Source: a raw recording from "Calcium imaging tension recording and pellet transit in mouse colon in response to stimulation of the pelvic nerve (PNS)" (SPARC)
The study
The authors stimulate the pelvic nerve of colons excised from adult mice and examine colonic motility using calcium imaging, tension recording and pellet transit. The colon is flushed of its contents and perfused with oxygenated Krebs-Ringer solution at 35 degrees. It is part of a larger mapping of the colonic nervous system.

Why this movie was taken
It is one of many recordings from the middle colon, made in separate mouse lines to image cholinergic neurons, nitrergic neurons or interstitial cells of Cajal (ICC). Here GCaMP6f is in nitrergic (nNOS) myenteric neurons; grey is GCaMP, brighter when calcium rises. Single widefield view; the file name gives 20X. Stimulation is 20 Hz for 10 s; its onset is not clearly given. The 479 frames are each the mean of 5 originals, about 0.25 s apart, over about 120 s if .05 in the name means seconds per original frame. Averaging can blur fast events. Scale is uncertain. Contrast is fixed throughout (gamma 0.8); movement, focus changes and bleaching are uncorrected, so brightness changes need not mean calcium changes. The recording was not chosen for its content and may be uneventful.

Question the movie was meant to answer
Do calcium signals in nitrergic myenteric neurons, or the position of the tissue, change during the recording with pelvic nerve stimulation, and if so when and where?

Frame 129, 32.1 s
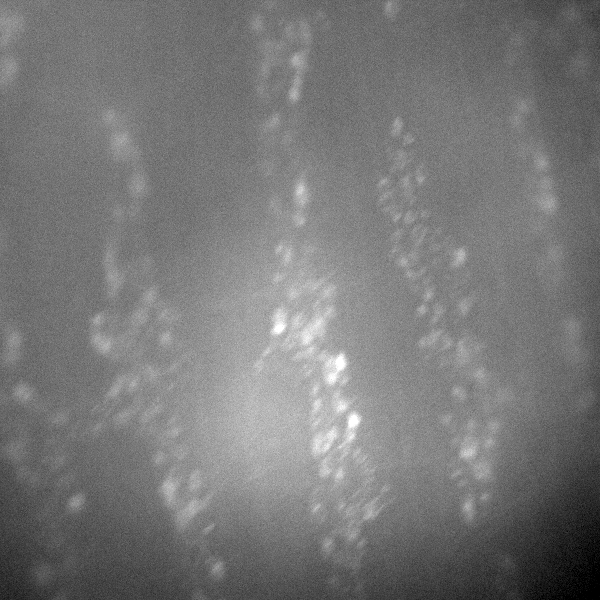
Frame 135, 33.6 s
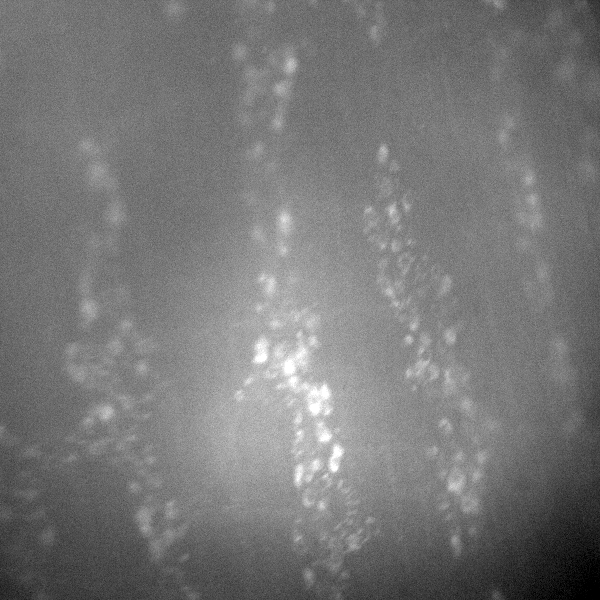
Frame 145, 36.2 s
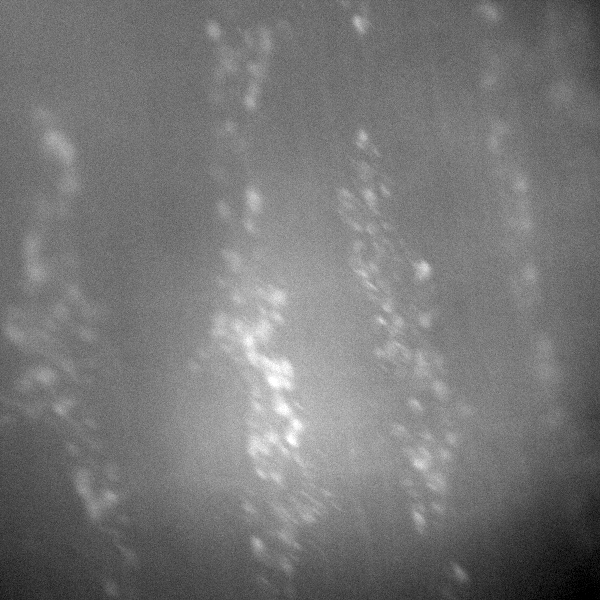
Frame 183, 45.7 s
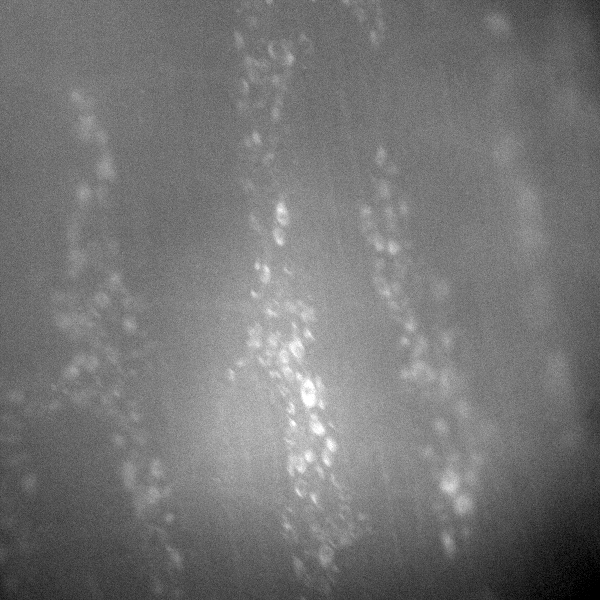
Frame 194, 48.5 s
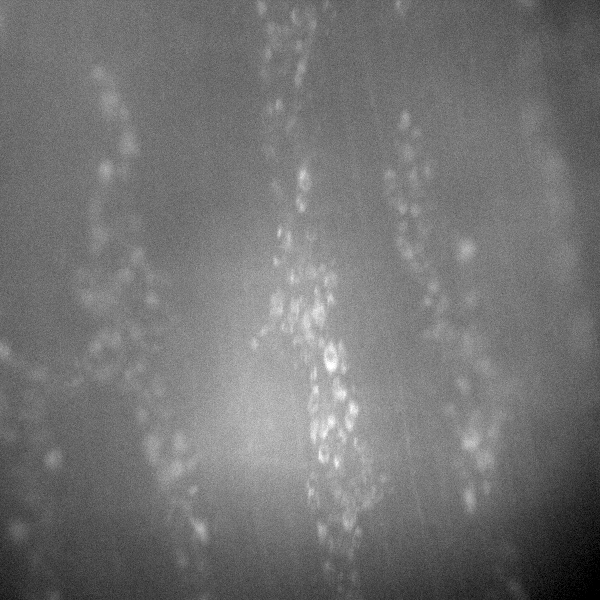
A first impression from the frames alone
Two-phase behaviour: partial recruitment at about 30-40 s, then near silence that begins close to the expected end of the pelvic train. Frames and notes: several usual cells are bright together at 32-34 s and still at 38-40 s, then from about 40.5 s almost none fires until about 62 s, although rings are sharp at 40.9-43, 50.5-53.7 and 60.8-61.5 s. The notes compare the pause with neurons switching off in a neurogenic contraction. If the published protocol applies (10 s train at 30 s), the switch from activity to silence falls at train end, not at the start of movement (about 30-32 s) or at the furthest excursion (about 38 s). Inference: the silence could be post-train depression, after-hyperpolarisation or synaptic run-down following pelvic drive, rather than contraction-linked inhibition. The two explanations predict different pause onsets.

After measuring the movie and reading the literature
Some gut neurons pause as few neighbours brighten
In one mouse colon movie, 11 of 26 active nitric-oxide neuron spots in the central ganglion went unusually quiet about 10 seconds after the likely start of pelvic-nerve stimulation while two or three neighbouring cells brightened, a known off/on pattern whose cause (nerve train ending or contraction starting) this movie cannot settle.

The test that would decide the cause, varying the train length or removing the stimulus, cannot be run here. There is one nitrergic trial, no trigger mark, and the right ganglion does not repeat the finding (1 of 17 spots, blurred).

Nitrergic myenteric neurons restrain colonic muscle, and many are known to fall silent during neurogenic contractions. The first reader saw activity at 30-40 s and then silence, and proposed a post-train effect.

After non-rigid registration, the silence is real in a subset. With spots chosen blind to 30-66 s, 11 of 26 in the central ganglion and 12 of 13 in the left are lower in the pause than in any comparable window outside that period. In 13 hand-picked off cells the mean falls to 0.02-0.06 from 0.26-0.39, below the 1% point of shifted data. Large injected transients would have been seen (91%), smaller ones less often (71%). Most of the 13 return at 62-70 s; 54-60 s is too blurred to judge.

Two parts of the description need narrowing. Recruitment at 30-40 s is weak: event rate and mean level are not raised, and the 32-34 s peak is no larger than later ones. And the ganglion is not wholly silent: three hand-picked neighbouring cells, two by the strict rule, are brightest at 40-43 s.

The group step is at 40.25 s (38.75-40.5). Single-cell stops scatter earlier, but each is compatible with a common stop at 40.25 s. That timing suits the first reader. The likely source protocol starts the train at 30 s, and motion jumps then. But the same paper places contraction onset 10.6 ± 2.6 s after distal train onset, to which PNS is likened. Train end and expected contraction onset therefore coincide.

I favour the published contraction-linked off/on switch (about 60%), because some cells switch on, starting before 40 s. Against it: only a few on cells against about 40% published, movement from 30 s without a pause, and circumferential shortening only at 54 s. Train offset remains at about 20%. Control cells dip at 36-41 s and bump near 46 s, so focus affects details. Averaging could hide small events but not create the pause.

The nearest paper, PMC11937701, reports the pattern and states that PNS shares it. What is left is a single-trial example of its timing with pelvic stimulation.

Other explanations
1. Train-offset effect (post-train depression, after-hyperpolarisation, run-down, or simple withdrawal of drive), about 20%. For: group step 40.25 s (38.75-40.5) and compatibility with a common stop. Against: little evidence that the cells were driven at 30-40 s; 2-3 neighbours turn on; long recovery. Not excluded, since train end and expected contraction onset coincide. The source paper says stimulus-long nitrergic activity occurs with proximal, not distal, stimulation.

2. Stretch or posture, about 8%. For: ganglion longest at 38 s, shortening from 40 s. Against: length is near baseline by 50-54 s while silence continues.

3. Focus, motion or illumination, about 5% for the whole 41-53.5 s pause. Against: injection recall, bright neighbours, and control cells at 0.31-0.41 during the pause. For: control cells dip to 0.09-0.15 at 36-41 s and bump near 46 s; right-ganglion spots rise at 41-53.5 s as a group, probably from focus or background.

4. Spontaneous lull or contraction unrelated to the nerve, about 7%: deeper than shifted data allow, but single trial.

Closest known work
Nearest: PMC11937701 (opened). Same: lines, tissue, protocol, off and on nitrergic subtypes. Different: off response shown for spontaneous and proximally evoked contractions, said to begin just before contraction; no nitrergic PNS timing seen. Left as new: only a single-trial description of nitrergic timing with PNS, onset about 40 s.

PMC4639702 (opened): nNOS-GCaMP3 neurons silenced or activated at the start of a spontaneous motor complex; no PNS.

PMC6416298 (not opened; abstract): tonic nitrergic inhibition in proximal colon.

PMC9837477 (not opened; abstract): sympathetic stimulation in guinea pig colon; different nerve and readout.

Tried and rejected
Rigid tracking lost the template at 36-44 and 54-58 s, so I used non-rigid registration. Peak counting overstates pause events because of the bump near 46 s. My first draft treated scattered single-cell stop times as evidence against train offset; a check does not support that and I dropped it. It also said 'most' cells; the unbiased count is 11 of 26. Duplicate frames: none; saturated pixels 0.03%.

Could processing make it? Averaging of 5 frames to 0.25 s cannot create a 12 s silence, but can hide brief or small transients (71% recall at 60% amplitude), so 'quiet' means no large events. Widefield projection mixes out-of-focus light, registration does not correct z, and gamma and fixed 8-bit contrast make amplitudes relative. The excerpt is one trial. No closer paper turned up.

